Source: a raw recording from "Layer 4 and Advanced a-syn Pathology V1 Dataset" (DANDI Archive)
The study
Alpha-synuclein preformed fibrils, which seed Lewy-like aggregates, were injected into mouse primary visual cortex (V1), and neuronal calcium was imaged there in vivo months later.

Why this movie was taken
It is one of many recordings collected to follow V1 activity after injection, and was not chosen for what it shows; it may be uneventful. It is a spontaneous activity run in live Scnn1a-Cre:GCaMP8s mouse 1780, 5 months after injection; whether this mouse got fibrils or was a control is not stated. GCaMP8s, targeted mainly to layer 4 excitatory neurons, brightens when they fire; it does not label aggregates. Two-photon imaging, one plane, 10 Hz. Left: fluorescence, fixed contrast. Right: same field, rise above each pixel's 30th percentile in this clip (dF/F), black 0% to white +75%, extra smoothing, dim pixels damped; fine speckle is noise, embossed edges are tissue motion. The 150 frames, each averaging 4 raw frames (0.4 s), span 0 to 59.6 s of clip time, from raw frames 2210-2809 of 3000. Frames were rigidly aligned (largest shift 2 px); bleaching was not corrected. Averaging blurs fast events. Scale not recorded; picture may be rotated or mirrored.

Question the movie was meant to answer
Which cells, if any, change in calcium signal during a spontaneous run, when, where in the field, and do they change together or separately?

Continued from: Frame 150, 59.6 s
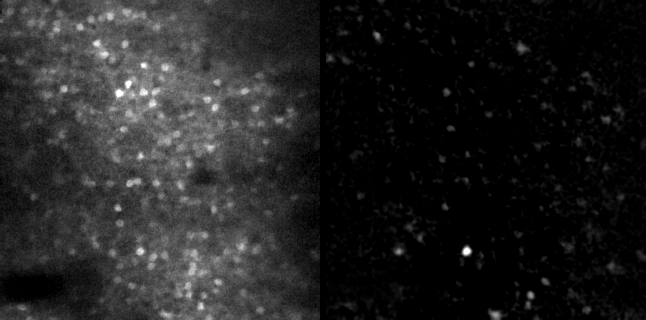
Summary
These V1 neurons, mostly layer 4 excitatory cells, fire without a driven stimulus. Spikes admit calcium, GCaMP8s brightens, and the signal fades as calcium is cleared. In this minute, small and changing sets of cells fired bouts lasting from under a second to a few seconds; at most about a tenth of the 190 cells followed were clearly active at once.

Some bouts were solitary. A cell left of centre stayed intensely bright at 21.2–24.4 s and fired again at 56.4 s, and a cell near the lower cluster did so at 58.0–59.6 s. Others were shared: a lower-cluster group at 12.4 s, three upper-central cells at 23.2–23.6 s and again at 27.2–28.8 s, several separate cells at 35.6 s, two distant cells at 48.0–48.8 s, and a compact group beside the small central dark gap at 50.4 s.

Neuropil, the pooled signal of many fibres plus out-of-focus light, swelled and collapsed repeatedly, as around 6.0, 14.4, 37.6, 43.2 and 56.4 s. It was nearly silent at 16.4, 25.2 and 35.2 s and lowest at 40.4 s. Strong somata often ignored these swings. In layer 2/3 of mouse V1, neuropil fluctuations are likewise coherent over at least 200 µm and far more correlated than cell pairs (PMC5519560). Recurrent and thalamic input could both drive the bouts, but the movie cannot separate them.

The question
The movie answers partly. Many compact somata clearly change, in all parts of the field where labelled cells are visible, and mostly separately or in staggered sequence. The clearest separate events are the left-of-centre cell (21.2–24.4 s), the central cell (37.6 s) and the cell near the lower cluster (58.0–59.6 s). The best shared event is the trio, which rose together twice and stayed bright at 28.8 s while neuropil was low. Linked cells also diverge, as the two compact somata do at 38.4 s.

The broad swells do not follow tissue displacement, and cell bodies stay sharp and in register when the haze collapses, so movement and refocusing are poor explanations. Synchronous weak activity in many fibres is likelier, but whole-image dimming cannot be excluded, above all near 40 s. Spike timing, connectivity and any effect of alpha-synuclein cannot be judged.

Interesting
1. Somatic bouts outlast or precede neuropil swells (2.0–2.8, 28.8 and 48.8 s). Local cells may be driven partly independently of the fibres around them. I am confident of the dissociation for strong cells, but not of its cause. Neuropil-subtracted traces with running or pupil recordings would test it.

2. The trio could be a recurring ensemble or chance overlap. The three traces rise and fall together more closely than 99.9% of time-shifted versions, but the cells were chosen because they coincided, and none brightened clearly in one minute of a grating run over the same field. Confidence in the repeated coincidence is high, and in an ensemble low to moderate. Compare its recurrence over all 3000 raw frames, then stimulate one member optically.

3. At 40.4 s the haze falls by about a quarter, nearly evenly across the field, and resting cell bodies lose about a tenth of their contrast. This could be a true network pause, or a brief dimming of the light or rise in blood absorption. The dimming is certain and its cause unknown. A calcium-insensitive second fluorophore, which would dim too only if the cause is optical, and a field-potential electrode would separate them.

